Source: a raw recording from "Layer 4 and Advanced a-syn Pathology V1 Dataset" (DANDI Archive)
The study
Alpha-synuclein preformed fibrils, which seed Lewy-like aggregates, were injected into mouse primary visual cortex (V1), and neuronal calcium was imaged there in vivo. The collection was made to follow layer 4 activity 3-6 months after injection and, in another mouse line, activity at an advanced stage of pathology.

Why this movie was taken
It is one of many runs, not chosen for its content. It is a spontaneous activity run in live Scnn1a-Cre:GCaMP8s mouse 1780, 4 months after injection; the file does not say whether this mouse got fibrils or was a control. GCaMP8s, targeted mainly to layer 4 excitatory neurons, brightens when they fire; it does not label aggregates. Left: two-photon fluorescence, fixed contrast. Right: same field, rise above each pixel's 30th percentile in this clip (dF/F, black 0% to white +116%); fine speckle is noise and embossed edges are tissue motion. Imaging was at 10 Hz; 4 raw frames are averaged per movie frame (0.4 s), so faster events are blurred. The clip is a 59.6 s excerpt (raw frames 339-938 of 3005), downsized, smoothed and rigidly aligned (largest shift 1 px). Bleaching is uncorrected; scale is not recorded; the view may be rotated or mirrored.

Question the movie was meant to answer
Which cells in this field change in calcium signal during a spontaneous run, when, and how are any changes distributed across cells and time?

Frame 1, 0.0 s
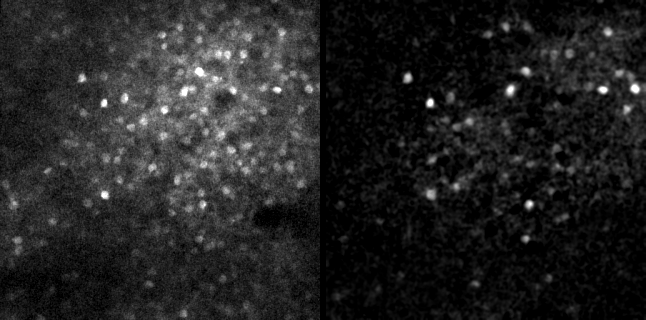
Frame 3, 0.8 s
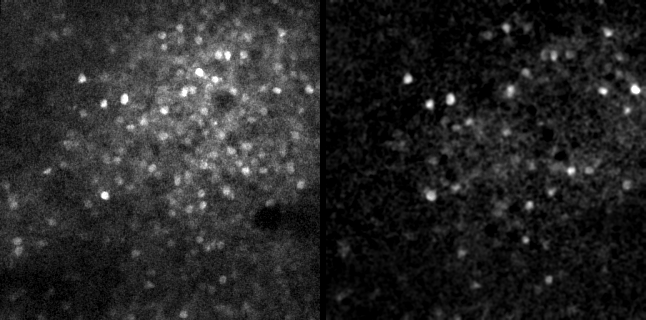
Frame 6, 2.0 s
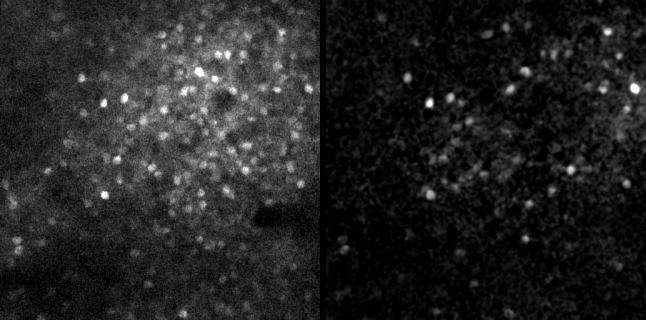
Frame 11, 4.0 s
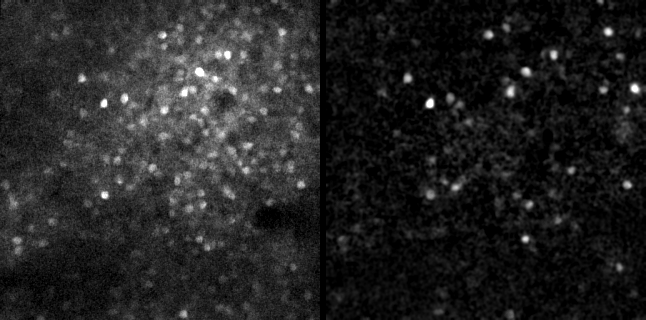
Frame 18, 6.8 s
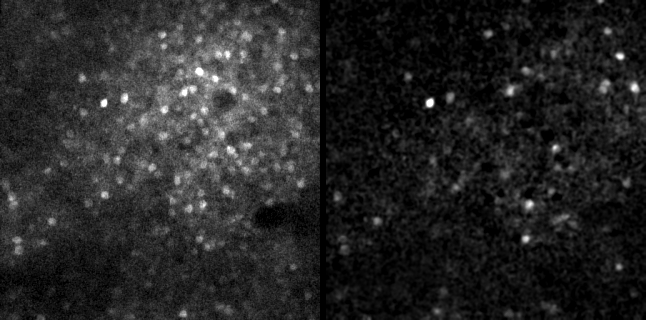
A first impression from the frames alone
Many early dark pits coincide with neurons that become active later, so they need not be motion. Seen: several recurring pits between 0 and 10 s lie, by eye, where neurons later brighten: the soma below the gap (strong from 28.8 s), the far-edge gap cell (from about 24.8 s), a neuron farther below the gap (35.6 and 49-52 s), and the modest somata between gap and soma. The upper-crowd neuron is also a pit at 8.8-9.2 s, just before it brightens. The notes used these pits as evidence for focal motion. Inference: because baseline is a whole-clip percentile, a cell that is dimmer early than for most of the clip shows as a hole whenever surrounding diffuse signal lifts. The early diffuse lifts at 6.8-9.2 s may therefore contain more real neuropil activity than the notes allowed. The same pits suggest that the late-active cells were darker for most of the first 24 s, through less tonic firing or through sitting out of focus, so they bear directly on the exchange of active cells.

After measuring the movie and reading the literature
Early dark holes are a baseline side-effect
In this clip the dark holes in the brightness-change picture sit on neurons that become brighter later; they appear because the whole-clip baseline includes that later brightness while the surrounding tissue starts slightly brighter, not because these neurons dim or shift sideways.

Two needed tests come first. Whether the late brightening is firing or focus needs a depth reference, which does not exist here. And the overlap is not shown to repeat: no other movie convincingly beats a null that allows for the baseline arithmetic.

In this clip, neurons that look like dark holes in the first ten seconds do lie where brightness rises later. A search blind to late activity found the reader's sites, and 10 of 11 pit somata were in the top quartile of late activity, against 23% of other somata. Shifted traces also make pits, with 42% overlap, so part is arithmetic; 10 of 11 exceeds it. Over all somata the relation is weak.

The holes are not dips. The baseline is taken from the whole excerpt, so later brightness raises it at these cells, while the neuropil is brighter before 24 s than after. The surround contributes +0.077 and the cell -0.030; an early-only baseline removes every pit and a flat surround leaves 1. The processing and choice of excerpt therefore produce the pits: another clip window would give another pattern. Display clipping affects the below-gap cell, and 0.4 s averaging blurs onsets but cannot make the pits.

That pits need not be lateral motion is supported: 0.3 px predicts at most 1.4%. That pits reveal neuropil in the 6.8-9.2 s lifts does not follow, since pits were no deeper in high-lift frames. A separate test leans to neuropil: the lift is diffuse and small in the vessel lumen; but the dark gap rose about 10% and most variance is unexplained.

The named cells were darker early. Activity is my preferred cause, about 60%, by inference: late traces fluctuate on their own, with a median 16% of variance shared with the falling cells. Against it, 7 of 11 onsets fall in 20-28 s, two cells mirror the falling cells (R2 0.76, 0.88), non-soma texture changes more than in any comparison movie and two cells are poorly resolved early, and vessel area steps at 24 s. A fall in neuropil could also cause that last step.

The nearest known result opened is FISSA (PMC5823956): a brighter surround gives false negative somatic signals under subtraction. Baseline choice (PMC8032960) and axial motion (PMC7318612) are known hazards. Little is new beyond this example. Injection status is not recorded, so nothing bears on alpha-synuclein.

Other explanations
1) In-plane motion makes the pits: rejected, about 2%. Shifts explain 5-37% of individual pit cells' early variance, but the predicted size is too small.
2) Small focus change at about 24 s: about 35-40% as a contributor to late rises, most plausible for the two step-like cells. For: non-soma floor-image correlation across 24 s is 0.925 against 0.960-0.984 in the five other movies; falling cells' half-fall times lie mostly at 23-25 s and one component holds 70% of the variance of changed cells; the far-edge and farther-below cells are poorly resolved early; vessel area steps at 24 s, 838-853 to 877-897 px at half-level, and by roughly 10-20% at fixed thresholds, the gap likewise. A fall in surrounding neuropil also enlarges a dark area at fixed threshold. Against: centroids move under 1 px, gap half-level area shows no matching growth, texture relaxes gradually over 23-30 s, a defocus term explains 7.6% of the step and soma dimming itself adds to that term.
3) True dips or inhibition: rejected.
4) Phasic lifts deepen holes: not supported; mean residual -0.112 in low-lift and -0.115 in high-lift frames of frames 1-23. Over frames 1-58 it is shallower in high-lift frames (-0.054 vs -0.076); the cells rise with the lift, r 0.59.
5) The 6.8-9.2 s lift is motion or illumination: less likely, not excluded. Diffuse R2 0.150, shift 0.006, defocus 0.004; most variance unexplained. Tissue rises 3-5%, vessel lumen 0.7%, but the dark gap about 10%, and the lift correlates 0.39 with the structural axis.

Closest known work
Nearest: PMC5823956 (FISSA; passages opened): subtracting neuropil can give negative signals when neuropil exceeds the somatic signal, with negative transients in simulation. Same: false soma decrease from a brighter surround. Differs: explicit subtraction, not a whole-clip percentile display. What is left as new is only the example in this display.
PMC8032960 (passages opened): choice of F0 changes event results; some negative mean amplitudes with an initial-window F0, possibly from bleaching. Same: baseline choice makes false decreases. Differs: cause and preparation.
PMC7318612 (passages opened): axial shifts of several microns alter intensity in mouse V1 and need an anatomical marker. Bears on rival 2; images synapses.
PMC5519560 (passages opened): V1 neuropil modulations coherent over at least 200 um. Bears on the lift; layer 2/3.
PMC8643497 (Methods passages opened): alpha-synuclein cortical calcium imaging with sliding 8th-percentile correction; passages do not discuss pits.
PMC8815790 (passages opened) and PMC11017743 (passages opened): context only.

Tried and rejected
My first reading that pit onsets are spread out and that outlines hold still was too strong: 7 of 11 onsets fall in 20-28 s and vessel area steps at 24 s. My first claim that the overlap recurs in 2 of 5 movies failed the arithmetic-aware null. The texture projection does not separate focus from activity. The sister run could not serve as depth reference: registration error 0.996, image correlation about -0.1. In a check the nearest detected somata to the far-edge and farther-below sites were other cells, so those onsets were not used. Shift-pit correlation (r -0.40 in y, frames 1-23) counts mildly for motion, but the predicted size is too small.

